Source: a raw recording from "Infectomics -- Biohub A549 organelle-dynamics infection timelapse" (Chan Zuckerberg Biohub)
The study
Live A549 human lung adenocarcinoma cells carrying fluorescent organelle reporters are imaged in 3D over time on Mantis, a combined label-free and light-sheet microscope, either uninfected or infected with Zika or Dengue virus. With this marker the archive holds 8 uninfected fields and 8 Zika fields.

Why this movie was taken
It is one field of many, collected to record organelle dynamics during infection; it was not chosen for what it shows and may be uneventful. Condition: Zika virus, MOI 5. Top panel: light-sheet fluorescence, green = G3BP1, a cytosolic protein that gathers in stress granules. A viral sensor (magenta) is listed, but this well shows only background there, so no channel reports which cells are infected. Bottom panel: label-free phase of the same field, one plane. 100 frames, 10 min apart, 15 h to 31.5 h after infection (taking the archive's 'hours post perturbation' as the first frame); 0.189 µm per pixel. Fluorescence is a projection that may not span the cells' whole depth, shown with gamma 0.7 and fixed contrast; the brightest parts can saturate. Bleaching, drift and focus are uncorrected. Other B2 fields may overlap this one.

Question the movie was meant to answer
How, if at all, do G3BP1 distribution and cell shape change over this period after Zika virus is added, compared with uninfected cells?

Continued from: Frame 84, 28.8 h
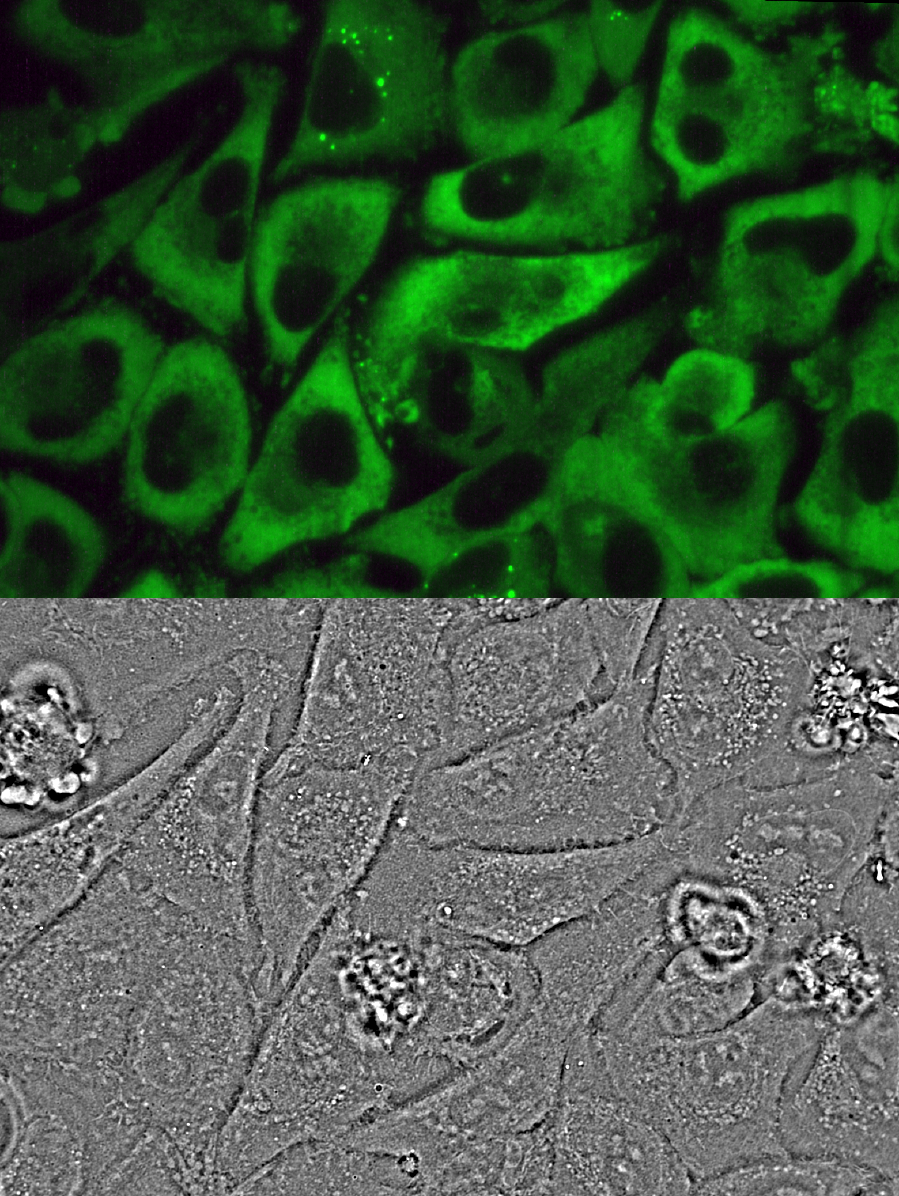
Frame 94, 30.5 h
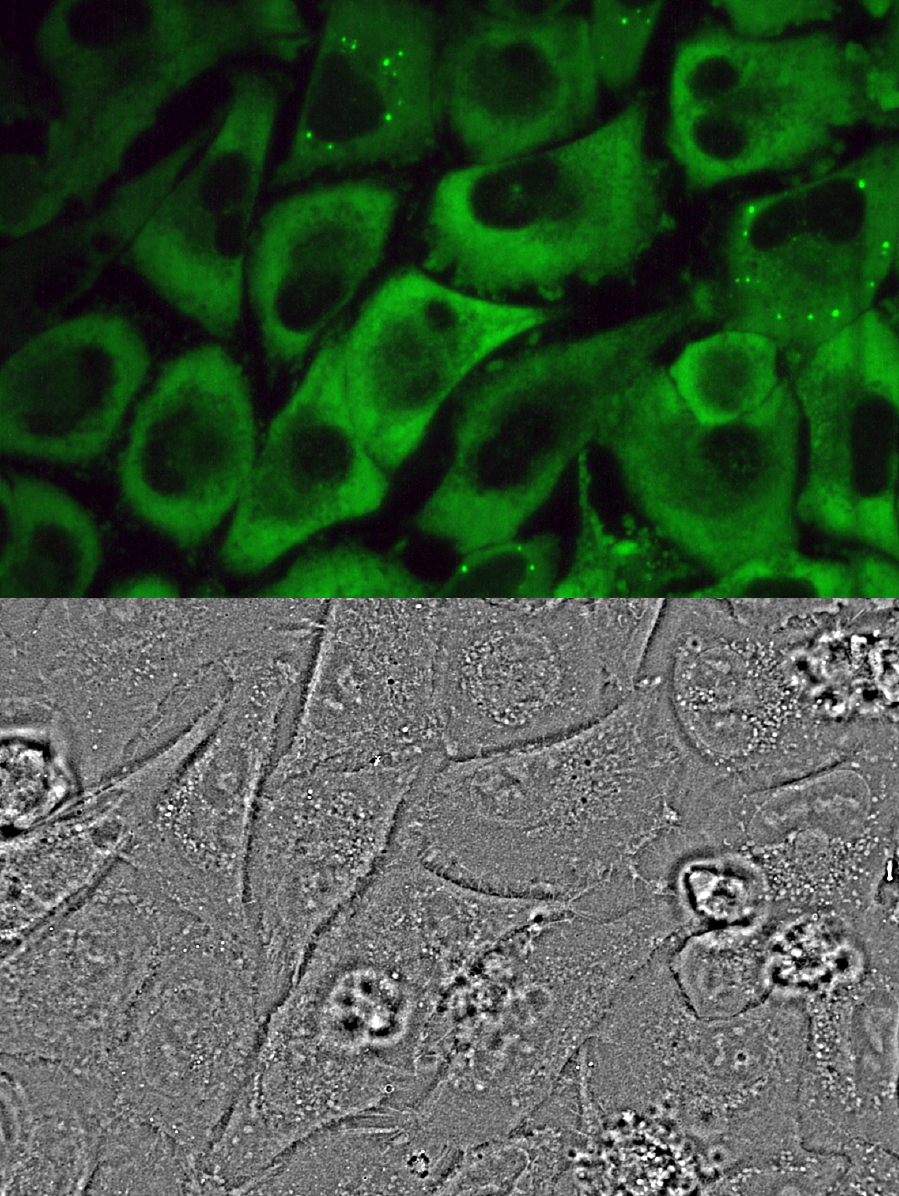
Death now reaches the first vacuolated cell: vacuolation was survivable for over eight hours, but not indefinitely. The cell turns round and coarsely granular by 29.3 h, loses its pockets and its nuclear exclusion of G3BP1 by 29.5 h, then breaks into blebs by 29.7 h. The neighbour at the lower edge, below the small bright cell, follows by 30.0 h and leaves a beaded G3BP1 strand where it had been attached. This is the cell that formed puncta at 24.2 h and then held a G3BP1 patch beside its nucleus to 29.5 h, so its death too came after redistribution, not out of a purely diffuse state. Both collapses look apoptotic.

The long-nucleus cell on the right abruptly gains puncta between 30.2 and 30.3 h, probably new stress granules; its diffuse neighbours argue against focus alone. The top and lower granule-bearing cells survive.

Surviving cells fill the losses: the bright central cell withdraws its tail, its upper neighbour advances a ruffled edge, and an elongated cell spreads where the vacuolated cell lay. Motility and adhesion therefore persist in these cells.

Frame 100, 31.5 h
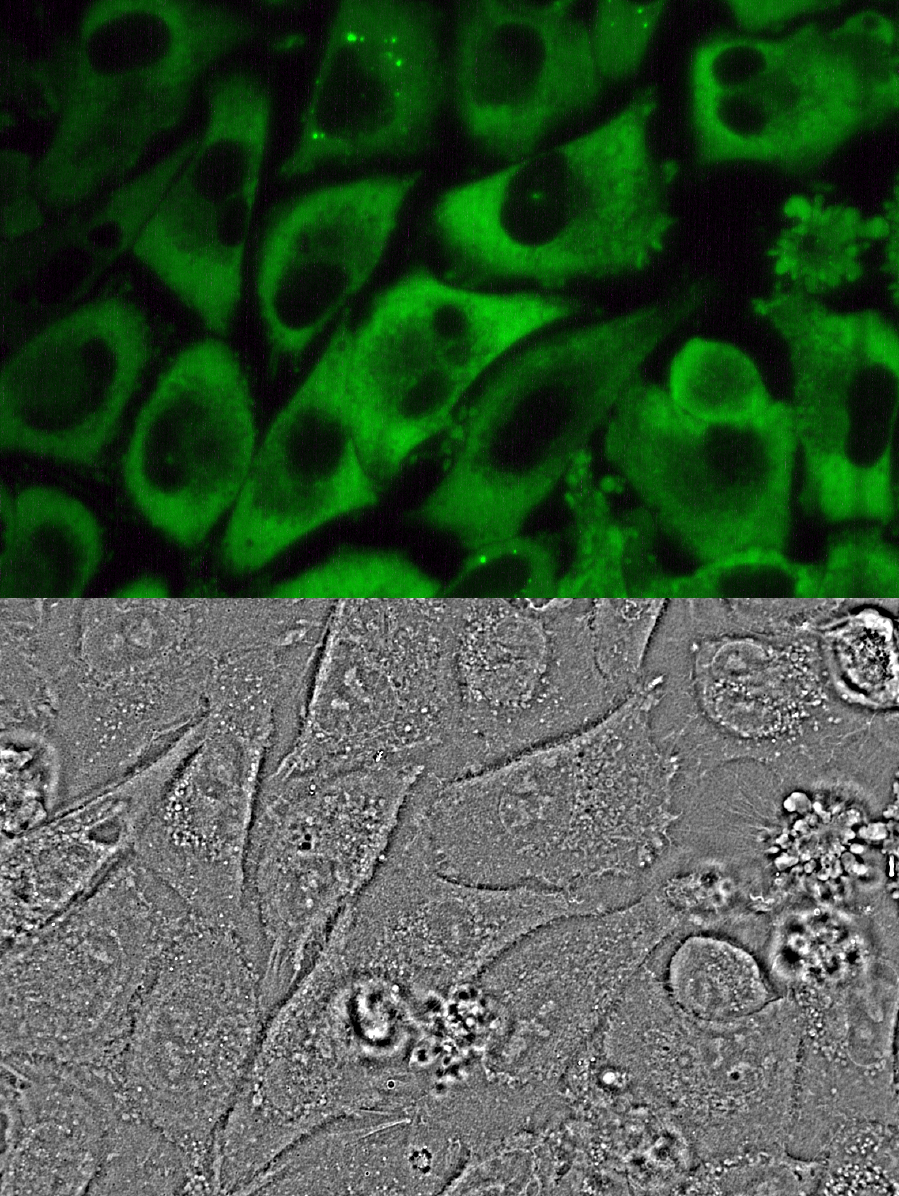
The long-nucleus cell on the right passes from granule assembly to death in about an hour, probably by apoptosis. Its G3BP1 puncta become fewer by 31.0 h, with one larger spot at its lower margin, consistent with fusion or partial dissolution. By 31.2 h it has torn away and rounded with blebs; one bright spot lasts to 31.3 h, and by 31.5 h only a rosette of G3BP1-filled blebs remains. Seven of the eight cells that died had shown G3BP1 puncta beforehand, so condensation marks cells at risk, at intervals from under an hour to several hours. It does not doom them on this timescale: the top and lower cells keep their granules to the end. Whether granules contribute to death or only report the same stress is not shown.

The small bright cell rounds by 31.5 h, with a sharper phase rim and fainter nuclear exclusion. It may be nearing death or division, or cytoplasm may overlie its nucleus.

By the end, most survivors remain spread with diffuse G3BP1, while scattered cells have formed granules or died. Uninfected cells of the same experiment show neither change, so Zika is the likely cause, although no marker shows which cells here are infected.

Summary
G3BP1 normally stays dissolved in the cytosol and condenses with untranslated mRNA when translation stalls. At 15 h these A549 cells form a nearly closed sheet with mostly diffuse G3BP1; puncta become resolvable in one dim cell at 15.2 h. One cell divides by 15.7 h, and neighbours keep exchanging territory. From 18.8 h, individual cells gain puncta, probably stress granules, often within ten minutes and at different times. The top cell shows them through 31.5 h; others lose theirs, and several then hold one G3BP1 patch beside the nucleus. Vacuolation appears in cells left of centre from about 20 to 21 h and in a cell on the right from about 26 h. Deaths begin at 25.0 h with the large lobed-nucleus cell, and seven more follow by 31.2 h; all but the first had shown puncta. Detachment, contraction and G3BP1-filled blebs suggest apoptosis, and at least two corpses still hold G3BP1 hours later, so prompt lysis is not seen. Survivors spread into the vacated spaces, and most keep diffuse G3BP1. Viral RNA sensing through PKR could explain the granules, but that link is not shown.

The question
Largely answered, at the level of whole fields. G3BP1 does not condense across the sheet; scattered cells gain puncta or a patch beside the nucleus while their neighbours stay diffuse (compare 17.2 with 21.3 and 25.5 h). Shape changes are also cell by cell: vacuolation (21.3, 25.5 h), then rounding, blebbing and fragmentation (25.5, 31.5 h), while survivors remain spread and motile. In three uninfected fields of this experiment sampled over the same hours, G3BP1 stays diffuse, cells divide and migrate, and no vacuolated cell, fragmented corpse or puncta-rich cell appears; the coarse, high-contrast share of the phase image rises from about 5% to 28% here but stays at or below 12% there. Two other Zika fields, one from another well, show the same puncta, vacuoles and fragmented cells. The control fields come from one well and may overlap, and no channel marks infection here. The blurred 15.0 h frame is a poor baseline for puncta, and focal shifts make apparent cell shrinkage, dimming and some granule onsets unreliable.

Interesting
1. Granules mark cells at risk but do not time death. Seven of eight dying cells had puncta first, from under an hour to about eight hours or more before, yet the top cell keeps them for nearly 13 h and the lobed-nucleus cell dies without any. I am confident of the association, but not that the puncta are stress granules or that they cause death. Tracking G3BP1 with a caspase-3 reporter, then staining for dsRNA, eIF4G and phospho-eIF2α, would test this.

2. A second G3BP1 pattern, a compact patch beside the nucleus, appears in at least four cells after puncta and in one before them; four of these five later die. In other work G3BP1 partly overlaps Zika replication sites (PMC6613768), but a centrosomal aggregate is equally possible. Co-labelling dsRNA, NS5 and the centrosome would decide.

3. Vacuolation lasts over eight hours in one cell and about two in another before apoptotic-looking collapse. Zika is known to swell ER into vacuoles (PMC6971992), and uninfected fields here lack them, but their identity is untested. ER and endosomal membrane markers plus a fluid-phase dextran would separate swollen ER, macropinosomes and extracellular gaps.

The small intranuclear G3BP1 spots, present from 15.2 h, also occur in an uninfected field, so they are probably not viral.

